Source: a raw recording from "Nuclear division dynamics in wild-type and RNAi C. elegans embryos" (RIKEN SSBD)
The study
The collection holds 3D time-lapse DIC recordings of early C. elegans embryos, either wild type (N2) or with one gene silenced by RNAi, made to measure nuclear division dynamics.

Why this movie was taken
It is one of many recordings and was not chosen for what it shows, so it may be uneventful. It films one embryo after RNAi of C07A9.2. The imaging is label-free DIC: there is no fluorescent marker, and grey levels show optical relief, not the amount of any molecule. The six panels are six focal planes of the same embryo, 3.5 µm apart, in reading order, so a nucleus can pass from one panel to the next. Scale 0.158 µm per pixel. There are 178 frames, 40 s apart, from 0 to 118.0 min; time since fertilisation is not recorded and anterior is not marked. Each frame was shrunk and divided by its median brightness, so overall brightness cannot be compared between frames. In this copy 107 frames are missing and black; these are gaps in the file, not events in the embryo, and divisions may fall within them. No untreated embryo is shown alongside.

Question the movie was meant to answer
When and where do nuclei divide in an early embryo after C07A9.2 is silenced, and does this differ from wild type?

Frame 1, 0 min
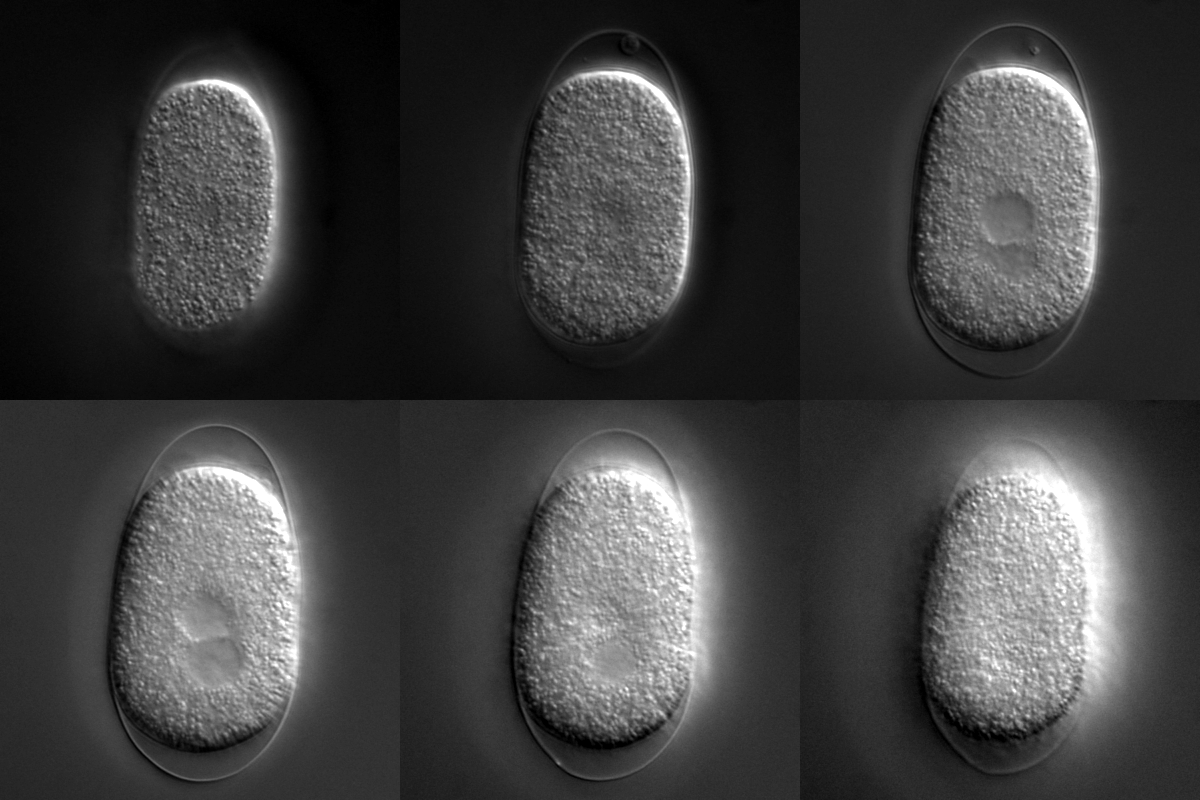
The embryo is a one-cell zygote, with maternal and paternal pronuclei now apposed but their envelopes still visible. They appear as two smooth, yolk-free discs pressed together in the middle focal planes, one slightly deeper than the other. Yolk granules and other organelles make the surrounding cytoplasm rough in DIC. No furrow divides the cell, and fluid-filled space separates it from the eggshell at both ends.

In wild type, sperm-derived centrosomes nucleate microtubules that draw the pronuclei together in the posterior half; dynein then centres and rotates the complex before envelope breakdown and mitosis. PAR polarity shifts the spindle posteriorly, giving a larger AB and smaller P1, which divide asynchronously. Here the pair sits off-centre, so that nearer end is probably posterior. A small body in the space at the opposite end, probably a polar body, fits this. Centration may be unfinished.

C07A9.2 is annotated as a homologue of BUD31, a spliceosome-associated protein, so its loss could act indirectly through faulty mRNA production. Maternal stores may carry the first divisions, with defects emerging later. The movie tests division timing and position; so far, pronuclear formation and meeting have succeeded, with no obvious abnormality.

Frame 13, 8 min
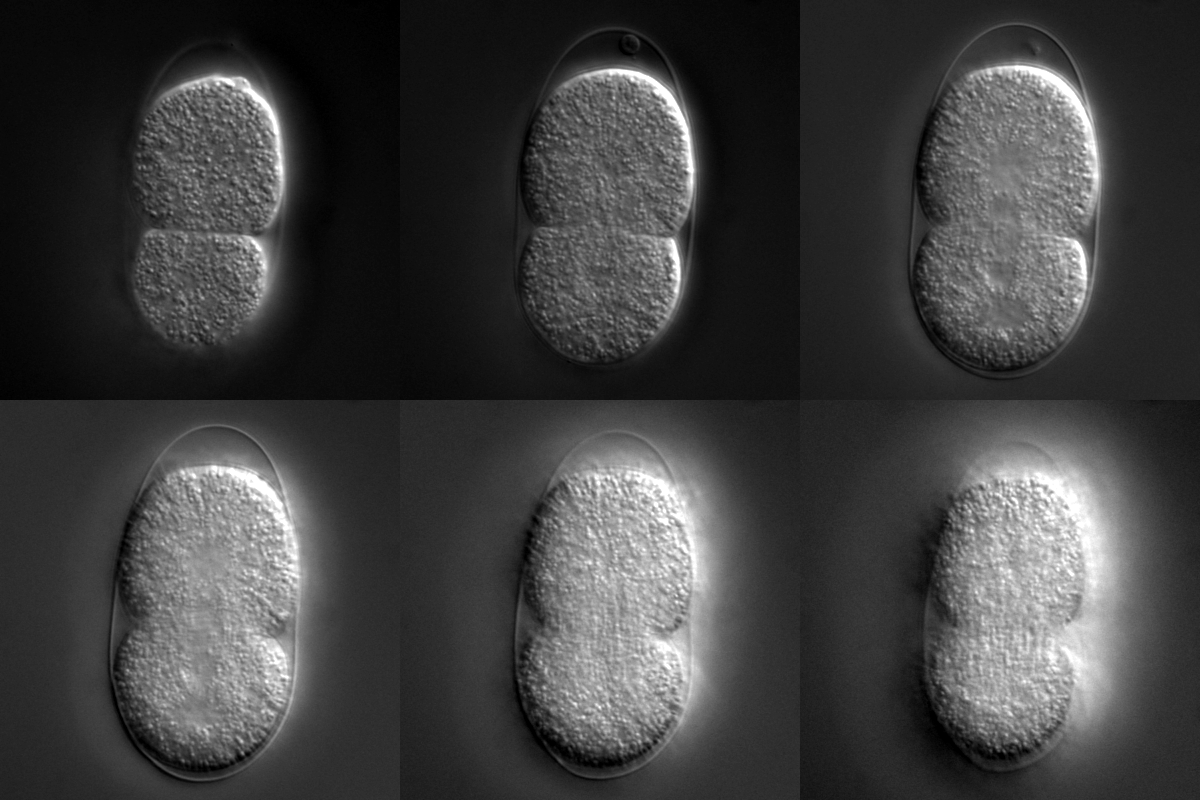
The zygote has gone through its first mitosis and is now in cytokinesis, so the spindle built, aligned and separated its poles within 8 min. By 5 min the pronuclear outlines had gone, leaving an elongated granule-poor zone along the long axis, as expected once the envelopes break down and microtubules exclude yolk. Chromosome separation itself fell in a gap.

The furrow forms between 5 and 8 min and closes from one side: a complete boundary spans the uppermost plane, while the middle and deep planes show only notches. Wild-type furrows are also often lopsided, driven by a contractile actomyosin ring. Granules radiate around a clear aster in the larger cell. Small clear areas nearer the furrow are probably re-forming daughter nuclei.

The smaller daughter, presumptive P1, lies at the predicted posterior end, supporting that orientation and showing that spindle displacement worked. The first division therefore looks grossly normal, though maternal protein could mask loss of C07A9.2.

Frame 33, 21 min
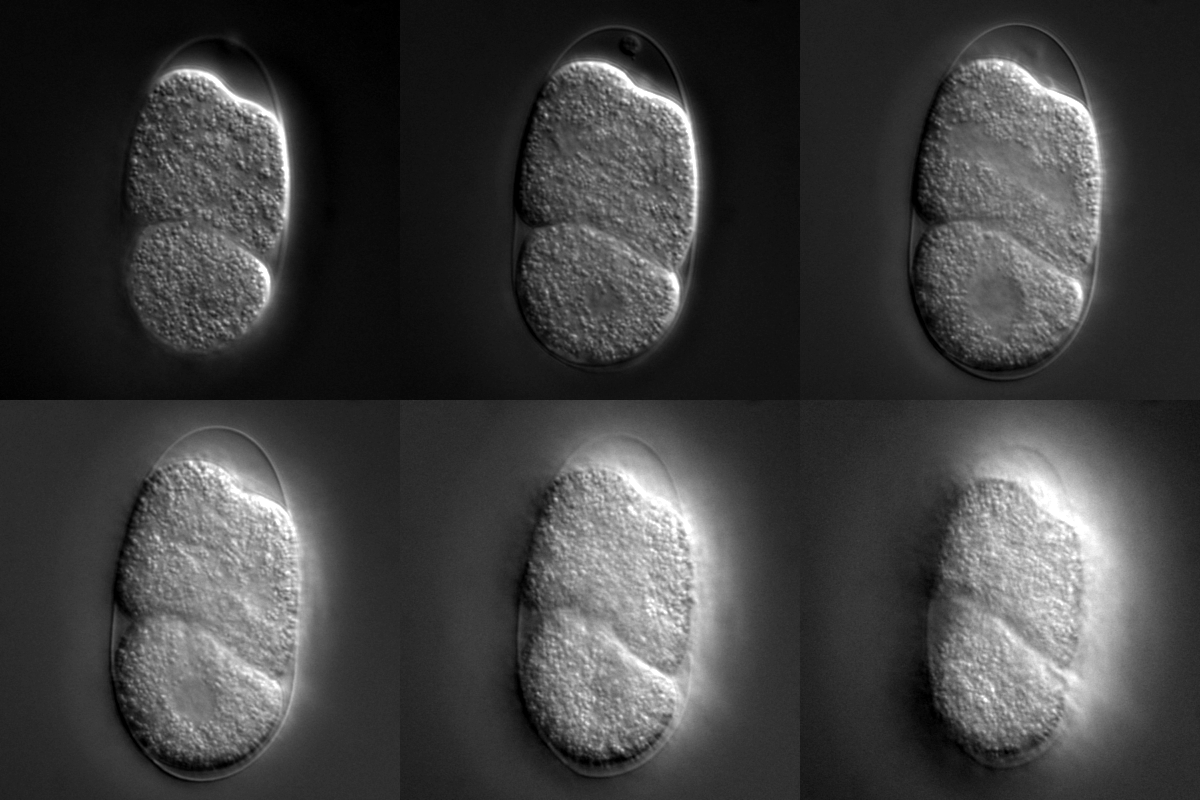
AB is now dividing ahead of P1, keeping the asynchrony expected from PAR polarity. By 13 min the first cytokinesis was complete and each cell held a re-formed nucleus. Both nuclei are prominent at 19 min, but AB also has a crosswise granule-poor zone, probably its assembling spindle. In the next 2 min AB elongates, its round nucleus gives way to an oblique clear band, and its anterior surface indents, which fits late anaphase with a furrow starting. P1 still has a rounded nucleus, though its outline is softer, so it may be approaching envelope breakdown.

The AB spindle probably began transverse and tilted because the eggshell is too narrow for the elongating cell. One end of AB slides posteriorly over P1, slanting their shared boundary. In wild type this skew makes that daughter ABp and sets the dorsal side.

About 13 min separates the two cytokineses, close to normal, so RNAi has caused no obvious delay.

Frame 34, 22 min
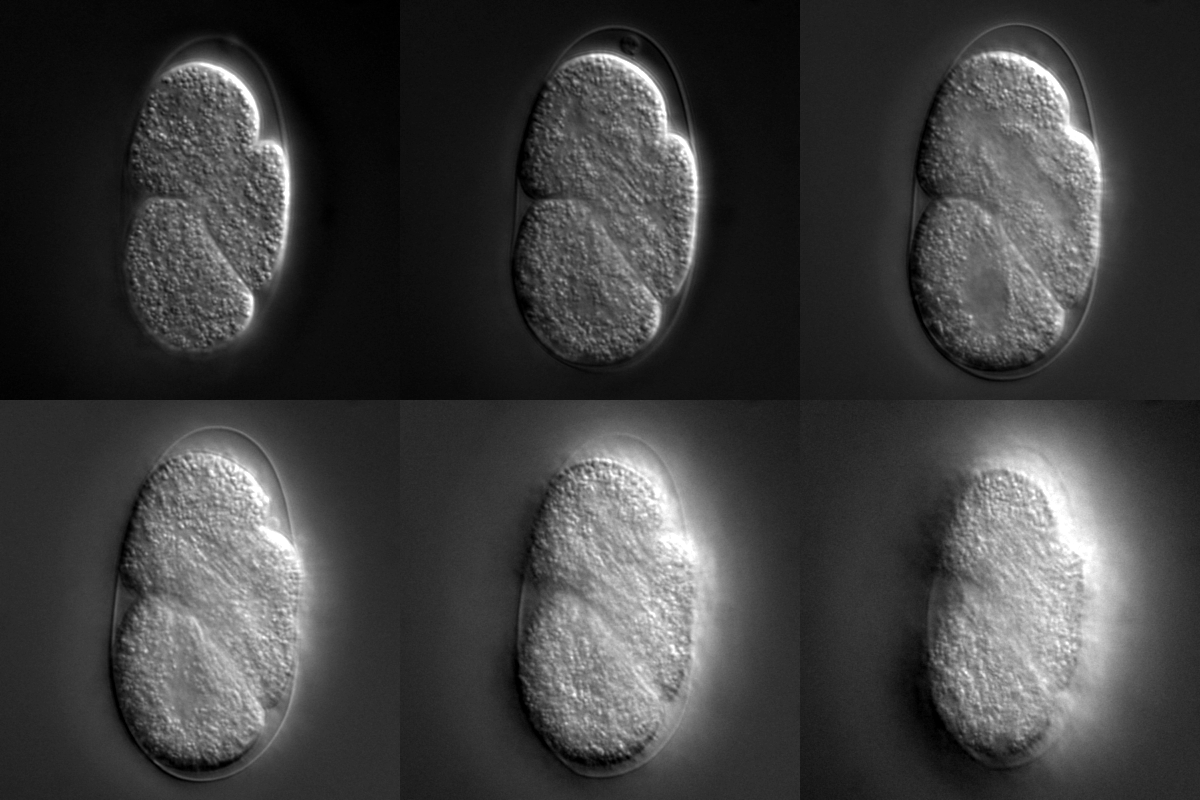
AB is now furrowing in earnest while its future daughters are pushed apart along the tilted spindle. Within about a minute, the shallow anterior dent has become a sharp cleft between a rounded anterior lobe and a narrower lobe extending posteriorly beside P1. Cytoplasm still joins the lobes, so cytokinesis is incomplete. The cleft is deep only on the free surface, where actomyosin constriction probably meets least resistance; no matching furrow is clear where AB touches P1. Granules line up in streaks along the long axis of AB, probably reflecting spindle microtubules and cytoplasmic stretching.

The presumptive ABp lobe has slid further over P1, steepening their boundary and squeezing P1 into a wedge, which strengthens the skewing interpretation.

P1 is probably entering mitosis: its round nucleus has become an elongated, blurred clear zone tapering toward AB. This suggests envelope breakdown and a spindle forming roughly along the anterior–posterior axis, as in wild type, though compression could also stretch the nucleus.

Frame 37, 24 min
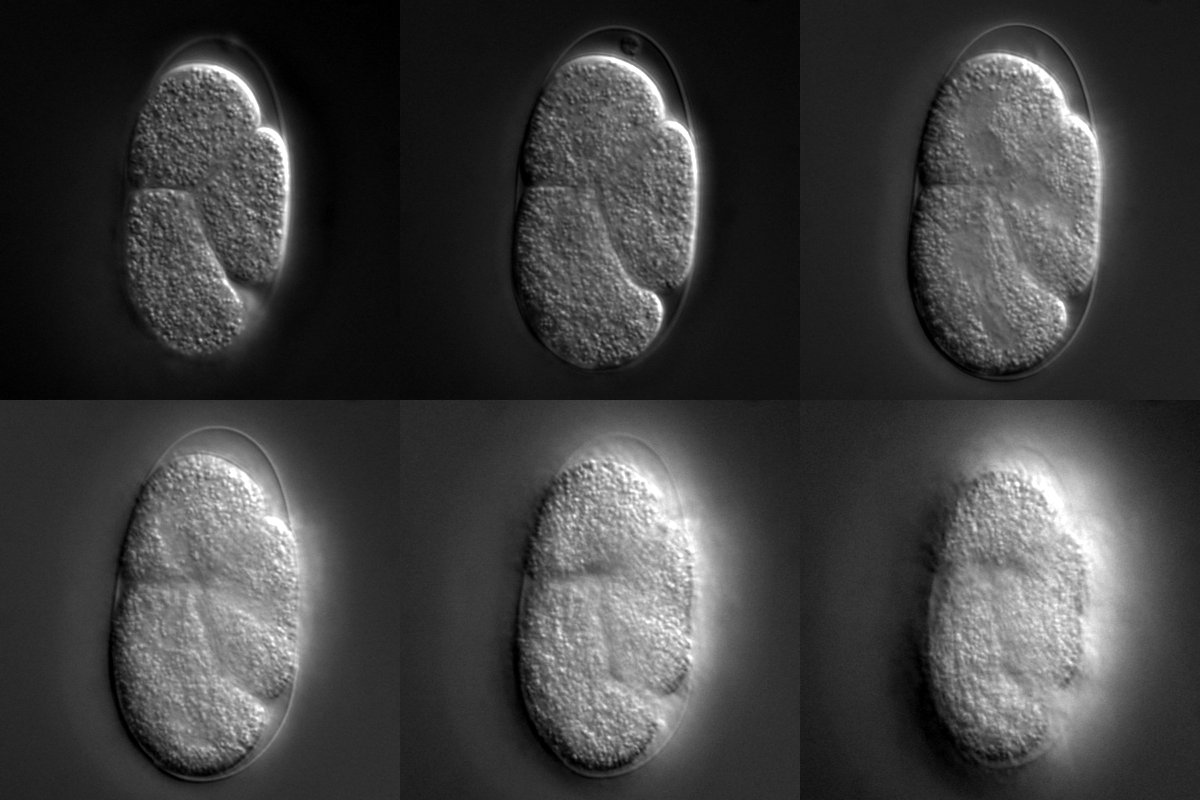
AB's two daughters are now settling into separate cells as the contacts among three cells take shape. ABa meets P1 along a nearly straight front, and ABp lies against P1's flank, so the boundaries converge on a three-way junction. The cleft between ABa and ABp persists, but only a faint line continues inward from it, so AB cytokinesis is probably close to finished rather than proven complete. Irregular clear areas in each daughter probably mark the separated spindle poles and re-forming nuclei.

P1 has changed from a pointed wedge into a longer cell with a blunt anterior end and a posterior lobe bulging beneath ABp. Its compact clear zone has become long streaks along the anterior–posterior axis, which strengthens the case for mitosis over simple squeezing and fits a lengthening, correctly oriented spindle, perhaps in early anaphase. Chromosomes are not resolved. The indentation beside ABp follows the contact between the cells, so it is not clearly a P1 furrow. P1 still trails AB by a few minutes, as in wild type.

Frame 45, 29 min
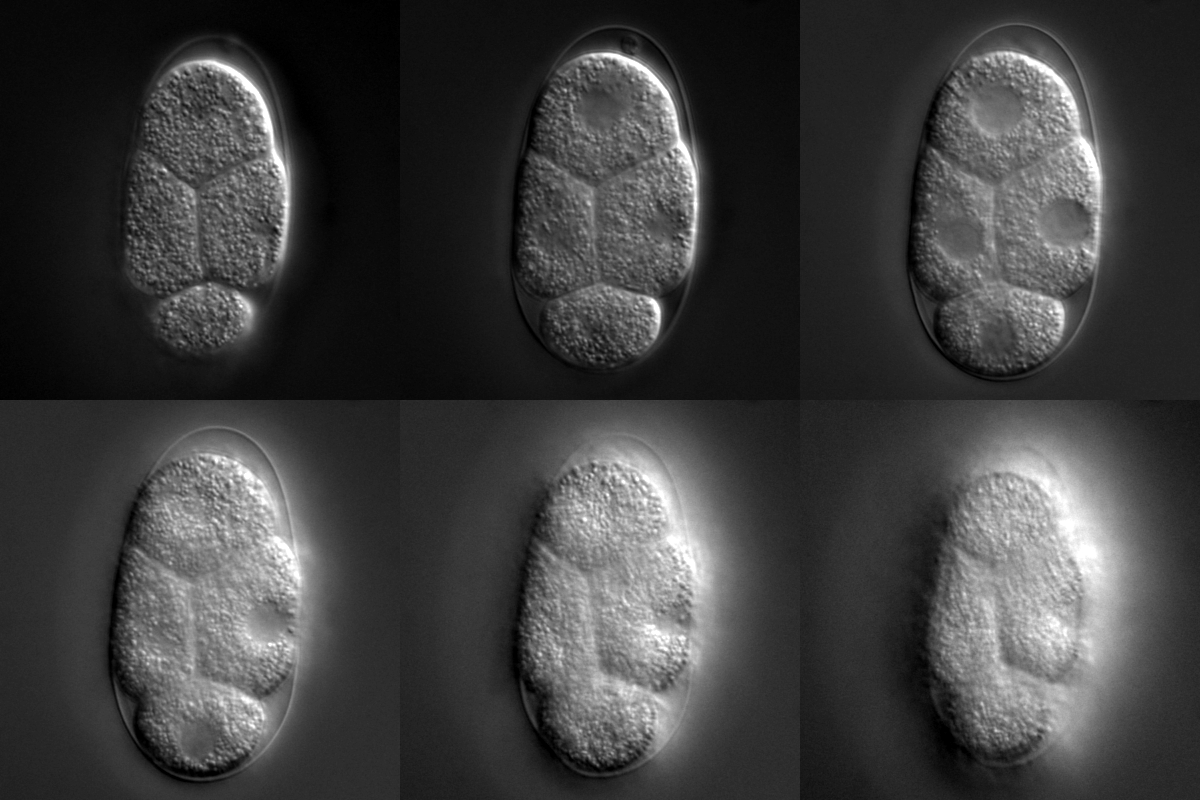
The embryo has completed its second round of division and is now a four-cell diamond, with all four nuclei re-formed. By 25 min P1 has a sharper indentation under ABp's posterior end and clear areas toward both ends of its spindle. A matching boundary in the deeper planes suggests late anaphase and furrowing, so the dent seen at 24 min probably marked the furrow site after all. The rest of cytokinesis fell in the gap before 29 min.

P1 has produced a large EMS and a smaller P2, so posterior spindle displacement worked again. ABa and ABp have large round nuclei; those of EMS and P2 are smaller or less distinct, consistent with their later mitotic exit.

ABp now lies opposite EMS along a long, straight contact that separates ABa from P2. In wild type, P2 touching ABp allows Notch signalling, and P2 touching EMS allows Wnt signalling. Both contacts exist here, though signalling itself is invisible. Division order and geometry still look normal after RNAi.

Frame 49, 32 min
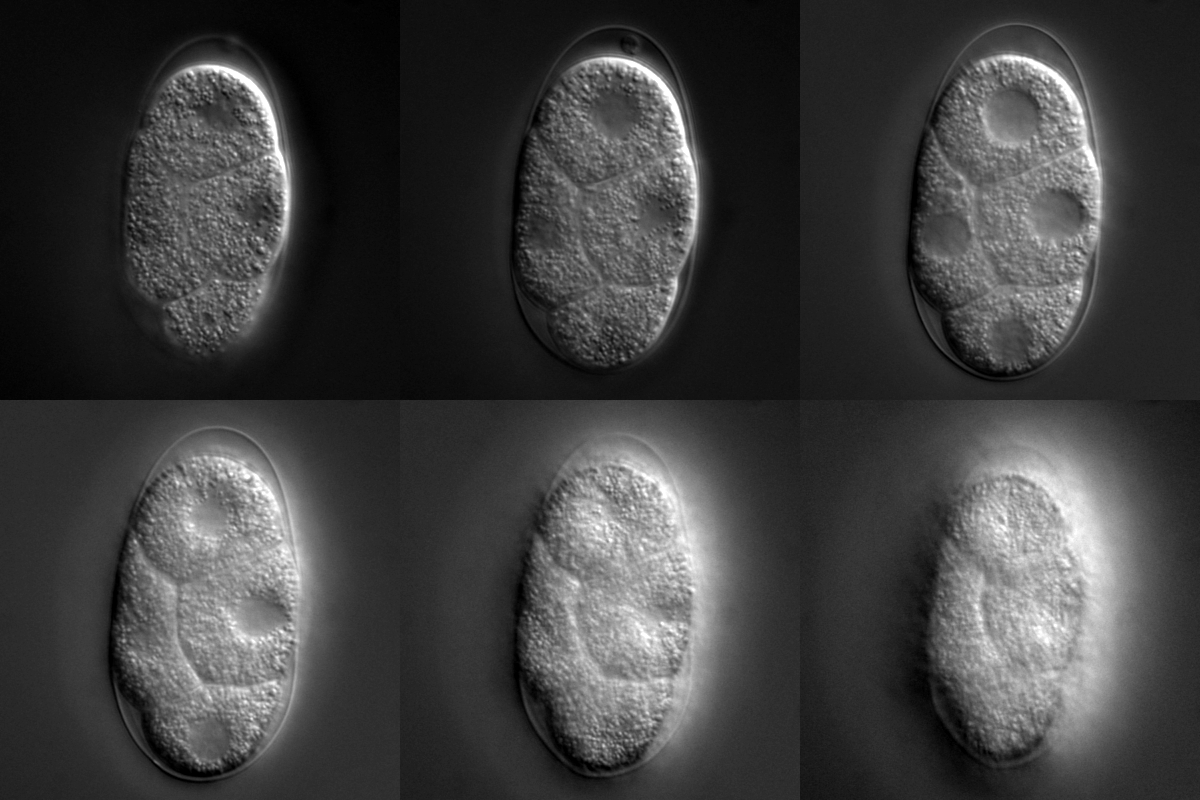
The four cells are in interphase, and their contacts are relaxing and spreading rather than any cell dividing. At 29 min P2 was a rounded cap with fluid-filled notches on both sides. By 31 min it has flattened against ABp and nearly closed the notch on that side, while a smaller gap persists beside EMS. ABp has broadened too, and its contact with EMS has changed from straight to bowed toward EMS in the middle planes. Cortical tension probably falls after mitosis, letting adhesion widen the contacts; a slight roll of the embryo could also contribute to the changed sections.

The broader ABp–P2 contact enlarges the surface available for Notch signalling, though its outcome cannot be seen.

The ABa and ABp nuclei remain smooth and round, and ABa's now spans more planes, consistent with interphase swelling. The EMS and P2 nuclei are sharper than at 29 min, and EMS's lies nearer its outer surface. No envelope breakdown is visible, so the AB daughters have not begun their next mitosis, as expected this soon after division.

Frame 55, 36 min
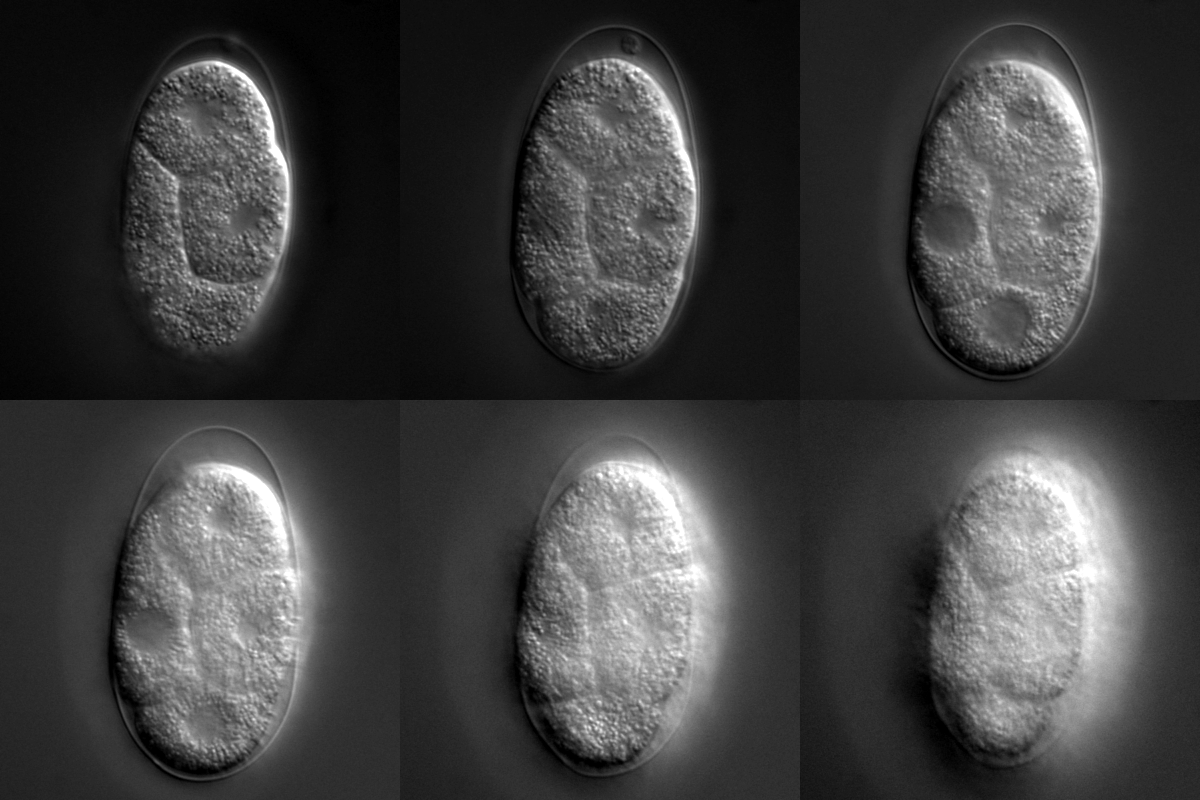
ABa and ABp have entered mitosis together while EMS and P2 remain in interphase, so the AB lineage again leads. Both AB nuclei lose their broad, smooth outlines between 32 and 35 min. By 36 min each is replaced by a small granule-poor spot that recurs through several planes, with granules streaming around ABa's spot in a deeper plane. This fits envelope breakdown and a spindle lying roughly along the viewing axis, seen end-on with asters at its poles; chromosomes are not resolved. In wild type these spindles form across the embryo and their skew helps set left–right asymmetry.

The EMS and P2 nuclei stay round and have enlarged, as expected before their later divisions. The AB nuclei fade about 13 min after AB furrowed, against about 12 min in wild-type recordings of the same collection. So small a lag cannot be assigned to RNAi; a cooler slide would do the same.

Between 35 and 36 min, the straight ABp–EMS contact appears in the uppermost plane, and the notch between EMS and P2 nearly closes. The cells probably rolled or rearranged inside the shell, since the polar body stayed put.

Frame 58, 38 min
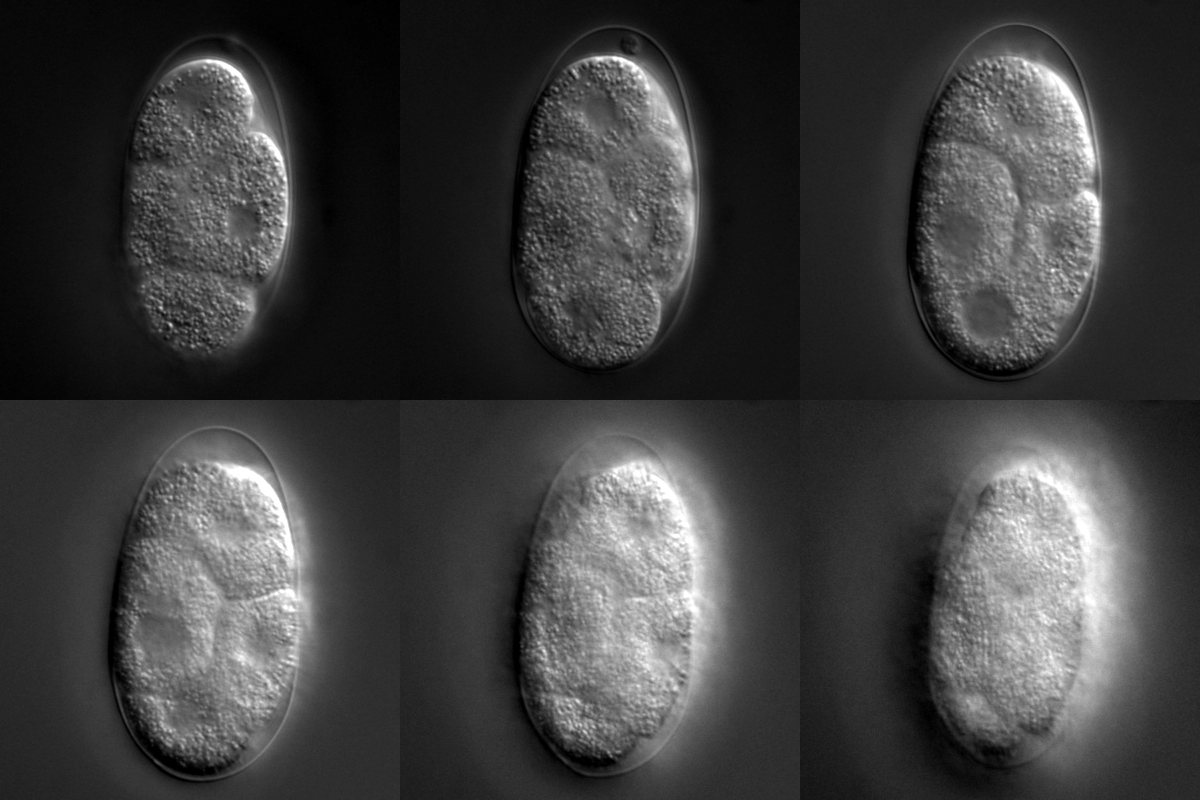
ABa and ABp are now separating their chromosomes, probably in anaphase to early cytokinesis, and pushing their daughters toward opposite faces of the embryo. Clear spots persist at different depths in each cell, while surface clefts deepen and the ABa–ABp border shifts anteriorly in the uppermost plane but posteriorly in the middle planes. This opposite shift fits elongating spindles skewing rather than a simple slide. Furrows lying nearly parallel to the focal planes would be hard to see, so completion is unproven.

In wild type, left AB daughters move anteriorly, a chiral actomyosin-driven skew that sets left–right asymmetry. If the first panel faces the viewer and the image is not mirrored, the upper daughters are the left ones, so the handedness looks normal.

EMS bulges as a dome beneath ABa, and the straight ABp–EMS border leaves the uppermost plane. EMS's nucleus has blurred into a broader clear zone, probably nearing mitosis; P2's stays round and crisp, preserving the expected order.

